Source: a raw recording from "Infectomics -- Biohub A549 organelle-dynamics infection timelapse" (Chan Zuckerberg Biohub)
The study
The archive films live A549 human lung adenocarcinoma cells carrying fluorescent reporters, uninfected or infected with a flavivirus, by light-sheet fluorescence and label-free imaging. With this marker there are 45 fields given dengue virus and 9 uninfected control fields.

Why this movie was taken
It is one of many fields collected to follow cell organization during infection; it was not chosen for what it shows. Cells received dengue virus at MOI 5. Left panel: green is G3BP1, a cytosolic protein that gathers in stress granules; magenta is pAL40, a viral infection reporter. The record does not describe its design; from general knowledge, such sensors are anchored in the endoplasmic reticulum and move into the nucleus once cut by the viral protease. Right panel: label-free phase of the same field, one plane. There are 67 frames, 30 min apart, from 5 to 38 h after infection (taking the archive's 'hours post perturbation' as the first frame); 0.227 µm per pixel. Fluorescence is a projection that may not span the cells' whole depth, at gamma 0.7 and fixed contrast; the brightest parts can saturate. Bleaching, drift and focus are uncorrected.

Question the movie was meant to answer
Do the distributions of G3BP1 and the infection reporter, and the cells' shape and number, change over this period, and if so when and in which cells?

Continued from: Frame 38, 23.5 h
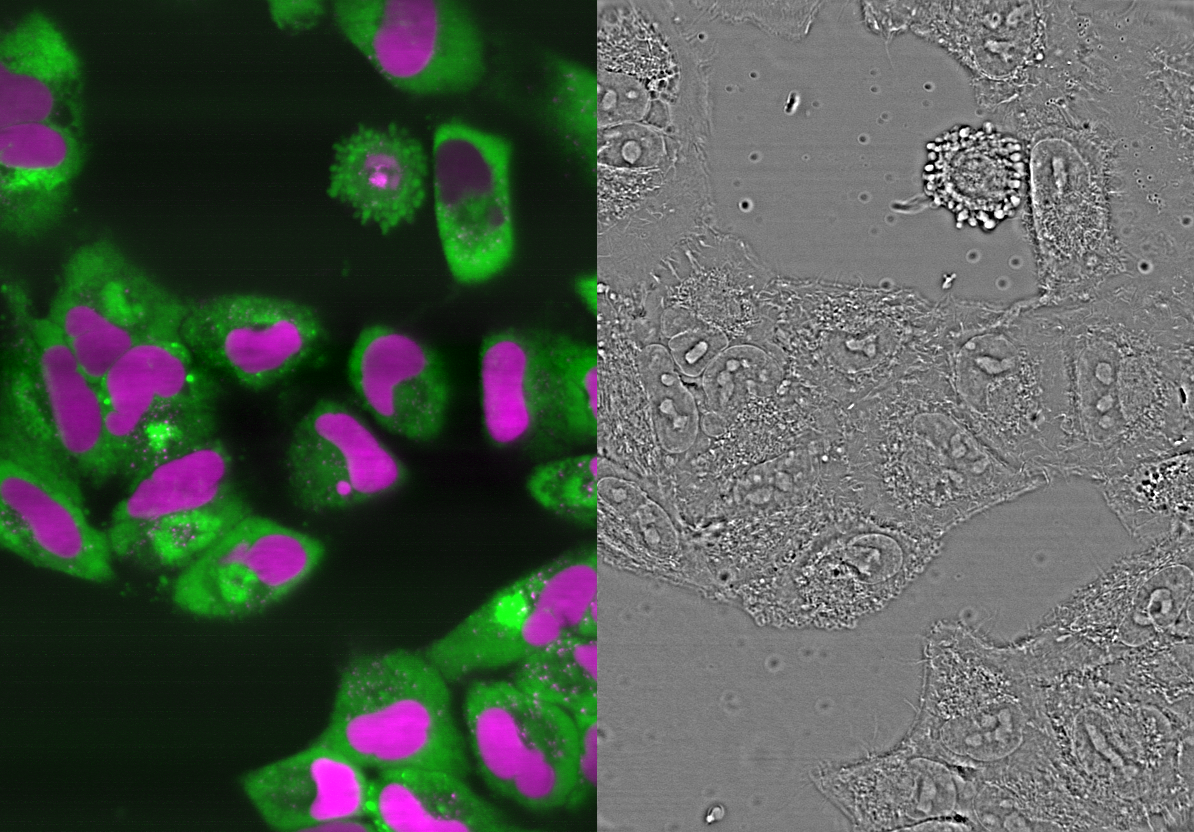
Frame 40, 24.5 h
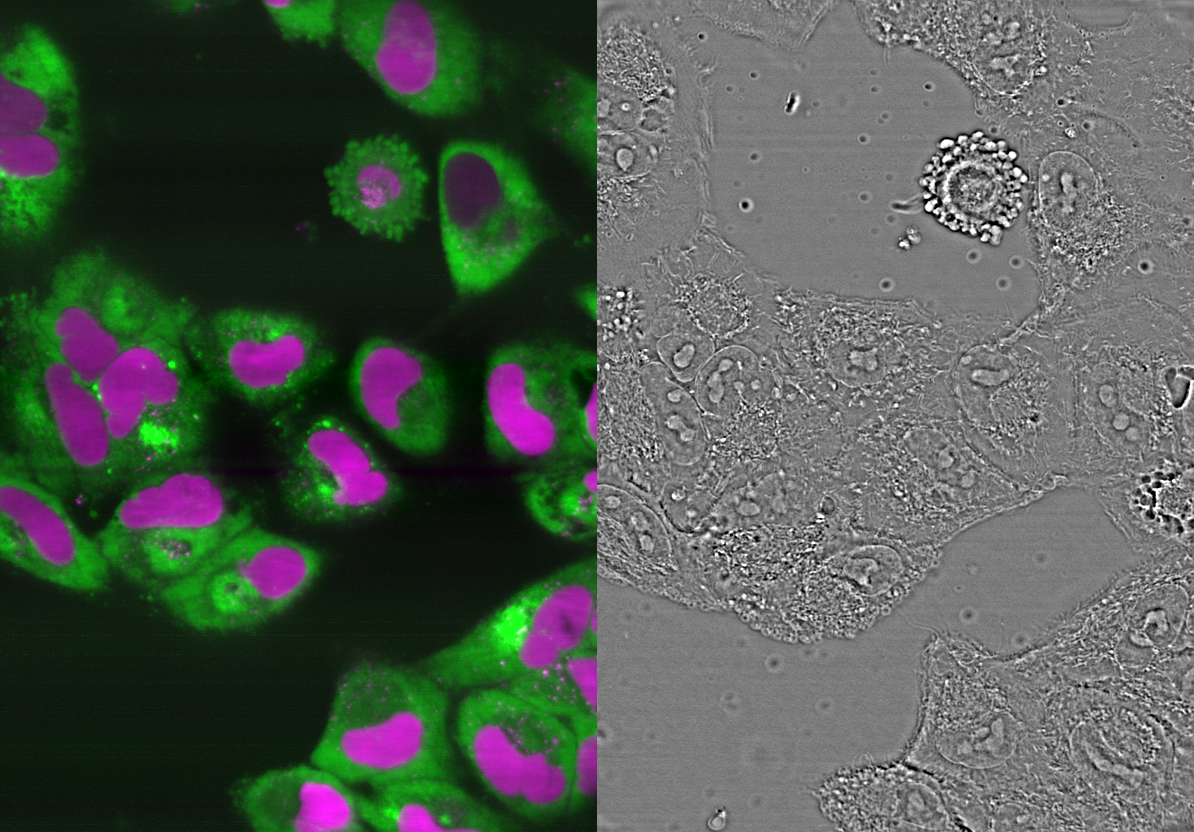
Stress-like condensation now sweeps through another cell quickly: in the bridge cell with the budded nucleus, G3BP1 is nearly smooth at 23.5 h, gathers in the nuclear hollow by 24.0 h, and forms foci on both sides of the nucleus by 24.5 h. The leftmost bridge cell also gains small foci. Such speed fits mRNA released by stalled translation and condensing with G3BP1, perhaps through PKR, though nothing here measures translation.

In the lower-right cluster, the compact mass enlarges, then loosens into a granular patch, which favours a dynamic condensate over a fixed aggresome. The ring in the cell beside the lower-edge cell encloses reporter puncta, supporting G3BP1 gathering around a perinuclear membrane compartment.

The reporter-filled bud is no longer separate by 24.0 h, so it may have been a connected nuclear lobe rather than a micronucleus, unless the nucleus now overlaps it. The lower-right cluster's lowest cell retracts and blebs by 24.5 h, while the upper pair's spread cell keeps its dim nucleus.

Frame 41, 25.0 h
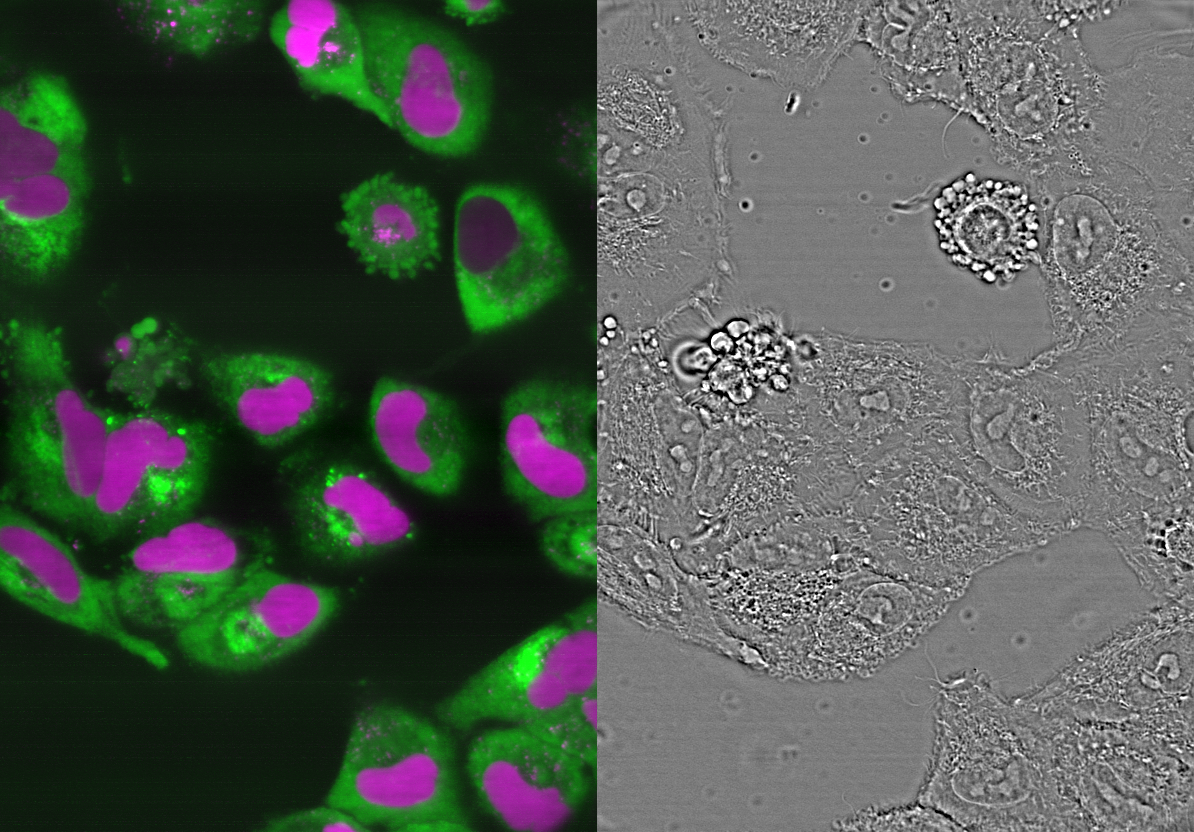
The first clear cell death occurs in the left cluster: its uppermost cell collapses within half an hour into a heap of large, refractile blebs, and the cluster's three reporter-bright nuclei become two. Only a small reporter-positive body remains in the remnant, and most of its G3BP1 is dim apart from a few bright blebs. This looks like apoptosis with nuclear condensation followed by membrane rupture and leakage of soluble protein, though a lytic death is possible. Viral damage is plausible but untested. This cell had gathered G3BP1 into a ring and then a bright patch around 22–23 h, and only a faint patch was left by 24.5 h, so its condensate had largely dispersed before it died. The upper pair's rounded cell, by contrast, is still intact and blebbing.

In the budded-nucleus bridge cell, G3BP1 foci become brighter and cluster around the nucleus. A small reporter-filled body is again distinct at its margin, so the bud I thought had rejoined may have been hidden by overlap. The left-edge cell extends a narrow process along the island's border.

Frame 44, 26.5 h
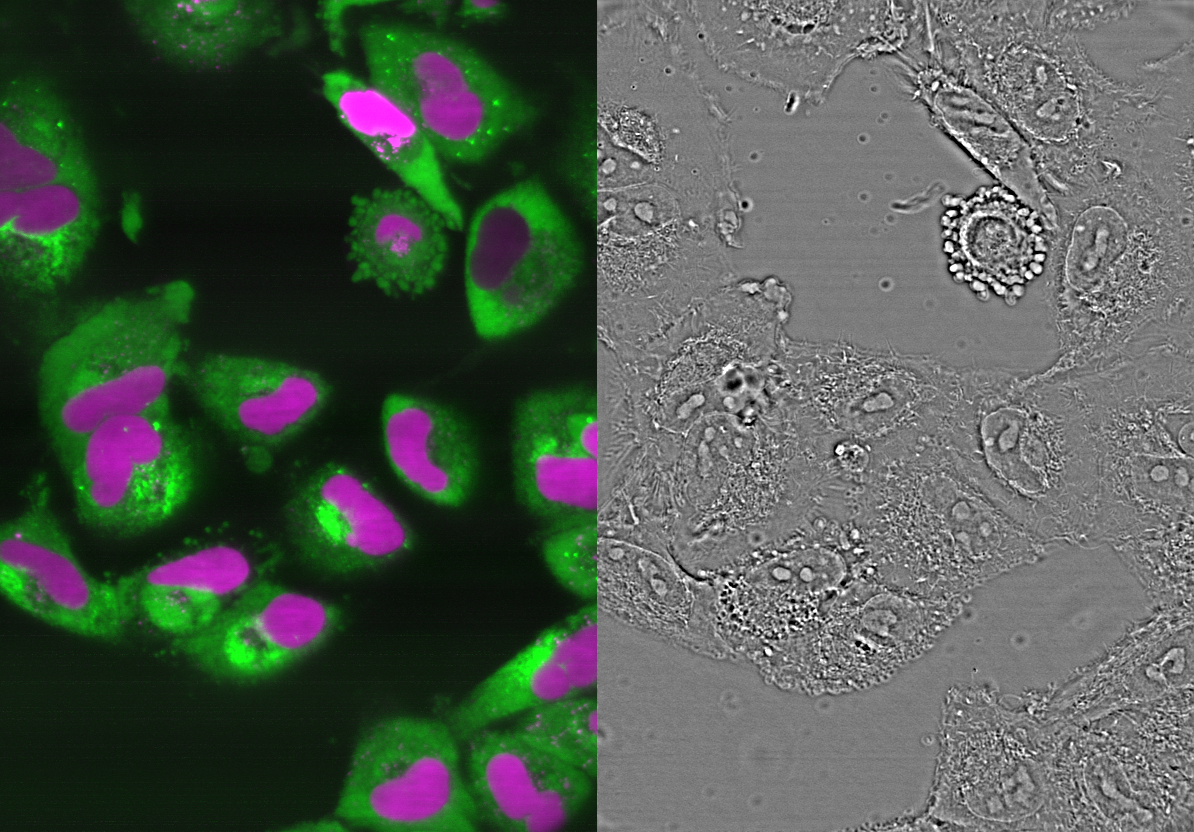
The left cluster is closing over its dead cell. The corpse loses its remaining G3BP1 and reporter signal by 26.0 h, as expected once membranes leak, and shrinks to a small dark remnant. Its less reporter-bright neighbour spreads a broad, G3BP1-filled lamella into the vacated space from 25.5 h and its nucleus turns nearly sideways. The remnant now overlaps this cell, so it may be being engulfed, though it could simply lie on top.

G3BP1 condensation keeps reorganizing around nuclei. In the budded-nucleus bridge cell, scattered foci give way to one bright mass in the nuclear hollow, favouring coalescence or transport toward the centrosome. The cluster's other survivor builds a granular patch that briefly looks ring-like at 26.0 h. The spread upper-right cell gains small, scattered foci by 26.5 h, so stress granules may be re-forming after their earlier clearance.

The strongly reporter-positive cell beside it elongates and migrates to the blebbing cell with G3BP1 still diffuse: high nuclear reporter neither stops motility nor predicts condensation.

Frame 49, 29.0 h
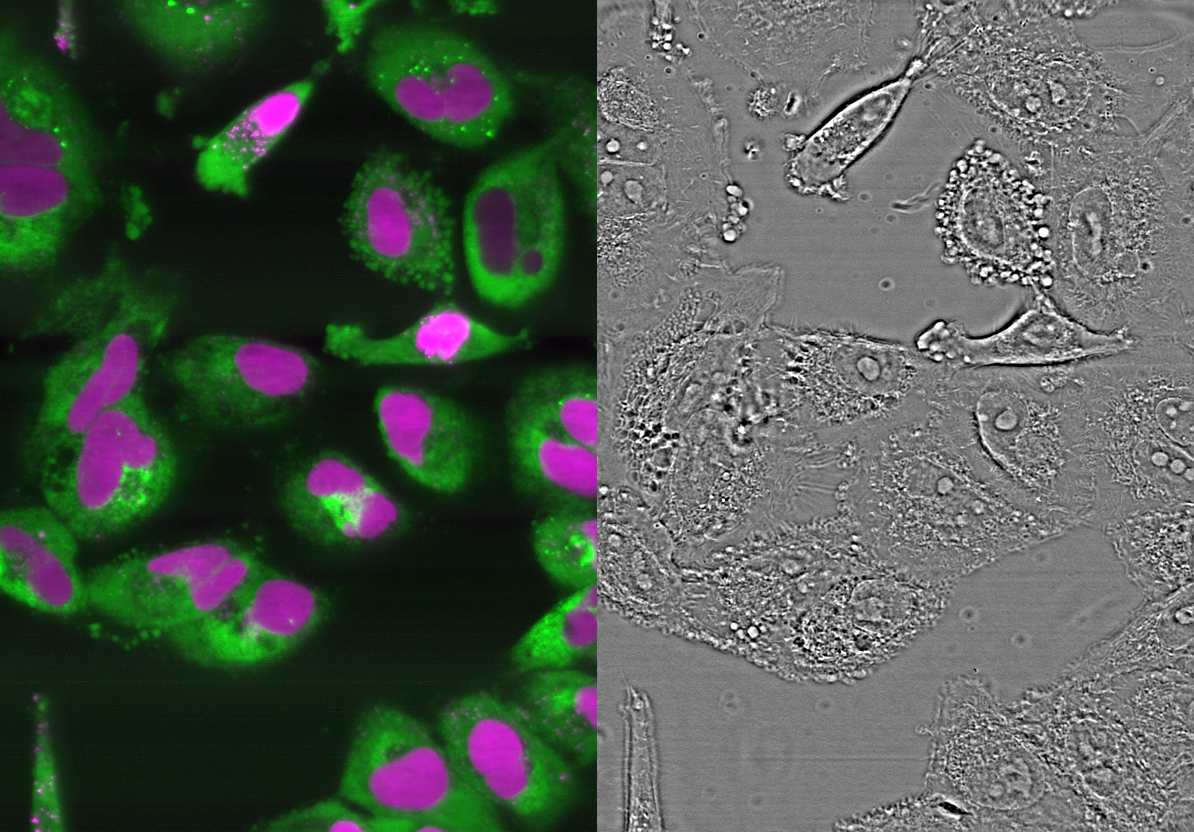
Reporter-bright cells are now strikingly migratory. The elongated cell pushes a process between the blebbing cell and its dim-nucleus neighbour by 27.5 h, then draws its nucleus through, stretched narrow at 28.5 h with reporter puncta ahead of it. By 29.0 h it lies along the bridge with a rounder nucleus, so the squeezing was elastic. Actomyosin probably powers this. A similar cell enters from above at 28.0 h, its front lobed with blebs, and a slender one from below; G3BP1 stays diffuse in all three. Slender motile cells also occur in an uninfected field, so the motility itself need not be viral.

The blebbing cell spreads, and its nucleus now clearly holds reporter, so rounding probably hid some of the signal I called dark. The dim-nucleus cell again shows a small, separate reporter-containing body beside its nucleus, as it did around 20–22 h, likely a bud or micronucleus.

G3BP1 condensation diverges: the upper-right cell keeps its foci, while the ring beside the lower-edge cell disperses by 28.5–29.0 h. In the budded-nucleus cell, the nucleus indents deeply around its mass. Dark, G3BP1-free holes appear in the left cluster's lower survivor, perhaps vacuoles or lipid droplets.

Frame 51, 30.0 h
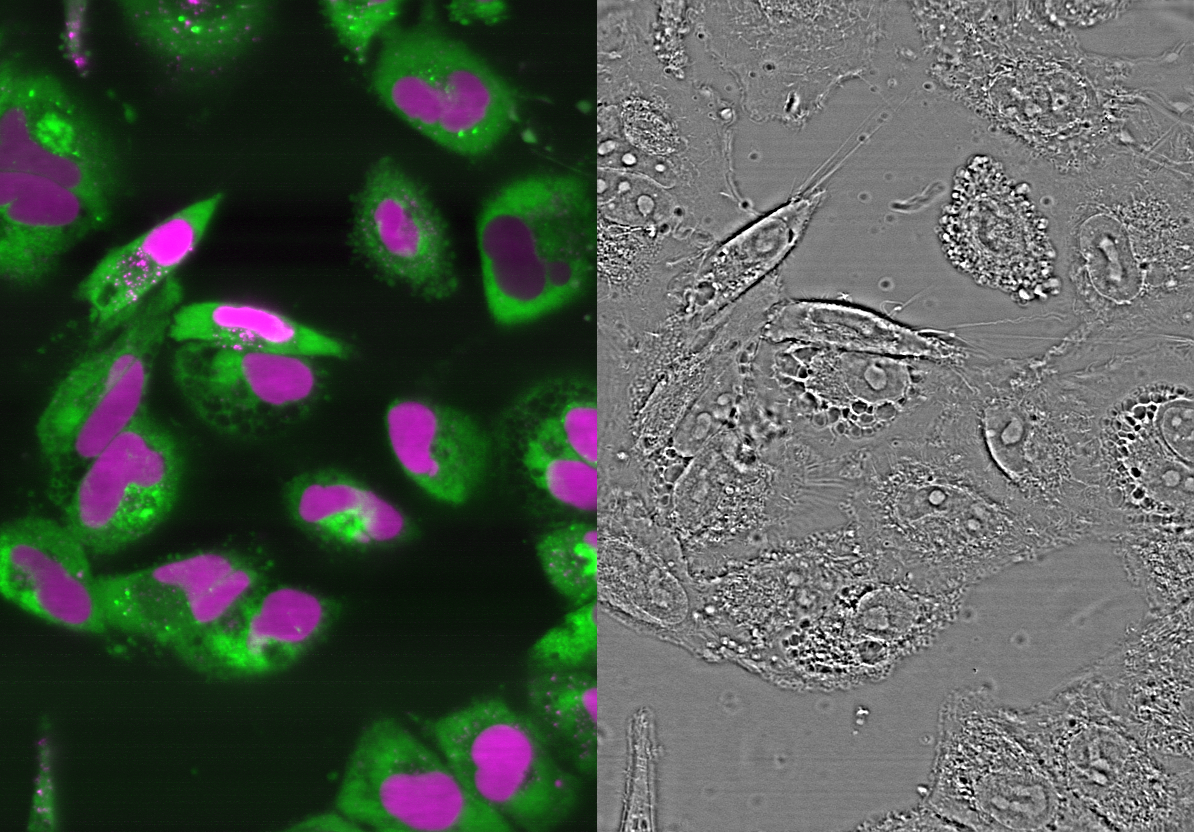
Several attached cells now vacuolate rapidly. In the leftmost bridge cell, small G3BP1-free holes appear at 29.5 h, and by 30.0 h large, clear compartments crowd its peripheral cytoplasm; a right-edge cell does the same, and the lower-edge cell more weakly. Their size and clear interiors favour fluid-filled vacuoles over the lipid droplets I considered. Swollen ER or endosomes/macropinosomes are possible sources; Zika virus causes ER-derived vacuolation in other work (PMC6971992). Uninfected fields show no such crowding at this time, which makes an infection effect plausible, but the organelle is not identified. Both nuclei and cell outlines stay intact, so this is not yet death.

The two elongated, reporter-bright cells keep migrating toward the left cluster, trailing retraction fibres. One moves over or beside the vacuolated bridge cell, its nucleus stretching again, while the other brings its lobed front onto the cluster's upper survivor. Their G3BP1 remains diffuse.

Condensation also spreads: foci in the upper-left column cell gather into a bright patch by 30.0 h, and scattered foci appear beside the lobed nucleus next to the lower-edge cell.

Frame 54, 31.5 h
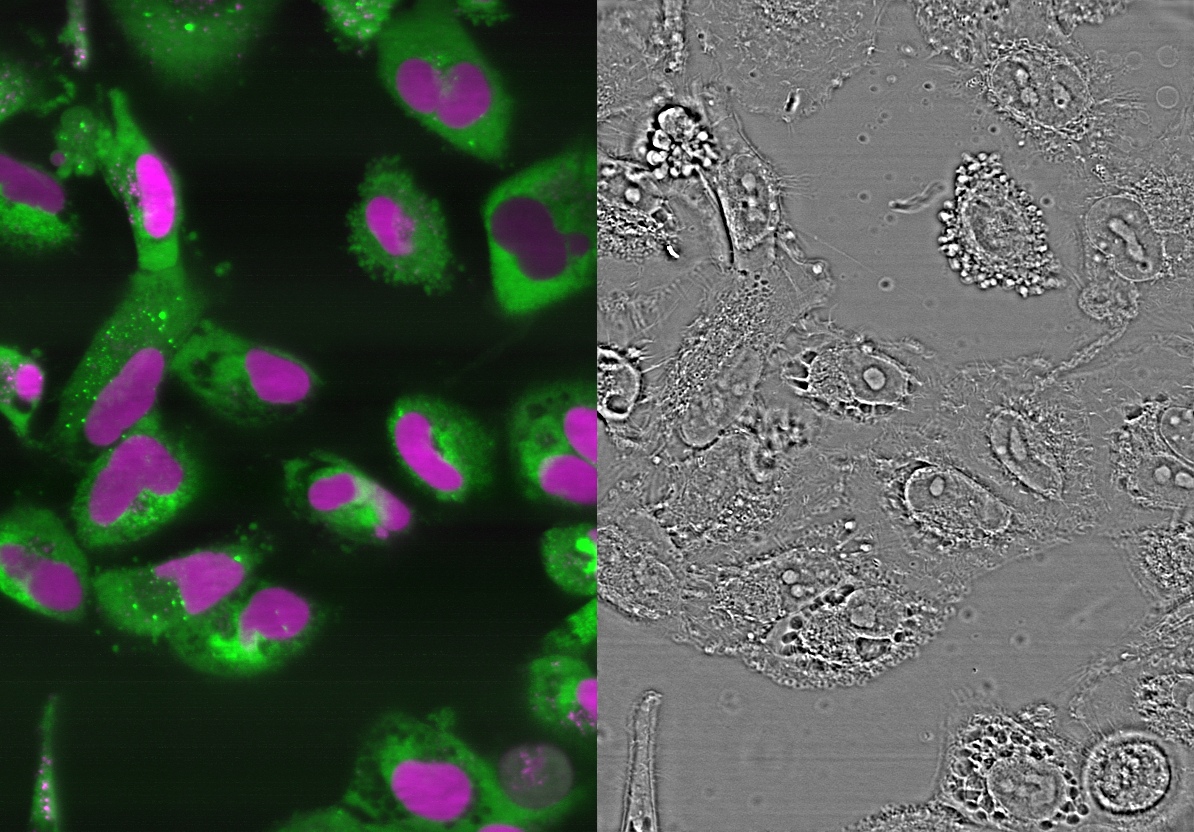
One infected-field cell enters mitosis while another dies. In the lower-right cluster, a reporter-bright cell with mostly diffuse G3BP1 carries vacuoles and dense texture at 30.5 h. By 31.0 h its nucleus has vanished as a compartment: reporter and G3BP1 mix evenly through a smooth oval, and by 31.5 h it is a round ball held by retraction fibres. This repeats the envelope breakdown and rounding of the early divisions, in which the signals also dimmed, probably because a tall cell leaves the imaged depth. It therefore looks like mitosis rather than lysis, with the reporter puncta remaining as membrane-bound or aggregated material. Neither strong nuclear reporter nor vacuoles stop this cell from entering division. Its neighbour vacuolates and stays attached, and the leftmost bridge cell survives with fewer holes.

The upper-left column cell loses its G3BP1 patch and its nucleus becomes irregular by 31.0 h; by 31.5 h it is a heap of refractile blebs with a small reporter-positive body, more like apoptosis. Its condensate dispersed before collapse.

New G3BP1 foci scatter through the left cluster's upper survivor from 31.0 h, probably stress granules. The two migratory cells separate, one reaching the new corpse, with G3BP1 still diffuse.

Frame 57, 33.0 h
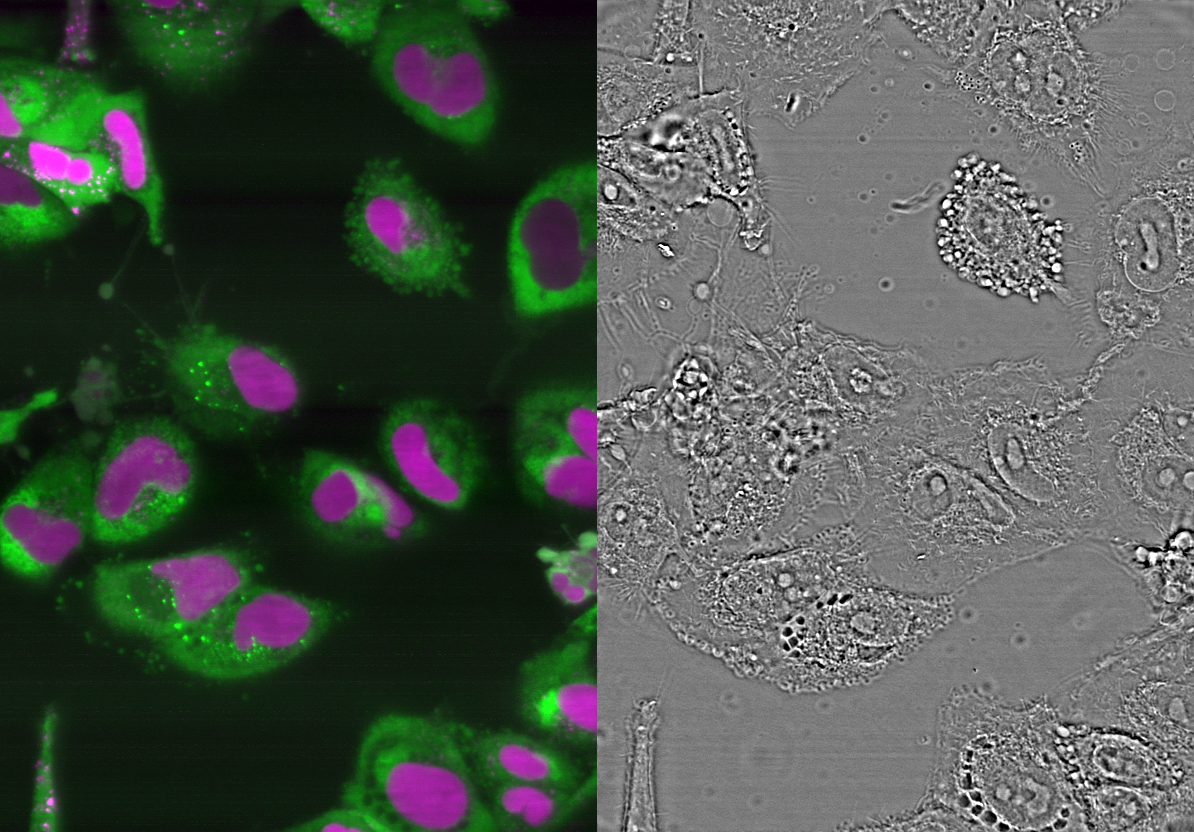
Division and death now run in parallel, and cells with G3BP1 condensates are among the dying. In the lower-right cluster, the rounded cell becomes two round cells by 32.0 h, and by 32.5 h these are blebbing daughters with compact, reporter-filled nuclei that again exclude G3BP1. They flatten by 33.0 h, and the upper one is already gathering G3BP1 beside its nucleus. The reporter returns to both nuclei as after the early divisions, so infection has not stopped the cycle in every cell.

The left cluster's upper survivor, spread and dotted with foci at 31.5 h, detaches into a small ball by 32.0 h, leaving retraction fibres, with a shrunken nucleus and dim G3BP1. Unlike the dividing cell, it is by 33.0 h a textured remnant with almost no nuclear reporter. Shrinkage followed by leakage suggests apoptosis with later membrane rupture, though another lytic route is possible. A right-edge cell with a bright G3BP1 mass becomes a blebbed heap with a fragmented nucleus by 32.5 h. All four cells seen to die so far had held condensates, two of them dispersing before collapse, but several survivors have held them too, so condensation does not settle a cell's fate.

Stress appears reversible elsewhere. The leftmost bridge cell loses its remaining vacuoles by 32.5 h as new foci, probably stress granules, form. The lower-edge cell's perinuclear mass disperses into scattered foci, again arguing against a fixed aggresome. Reporter-bright cells with diffuse G3BP1 crowd over the upper-left corpse.

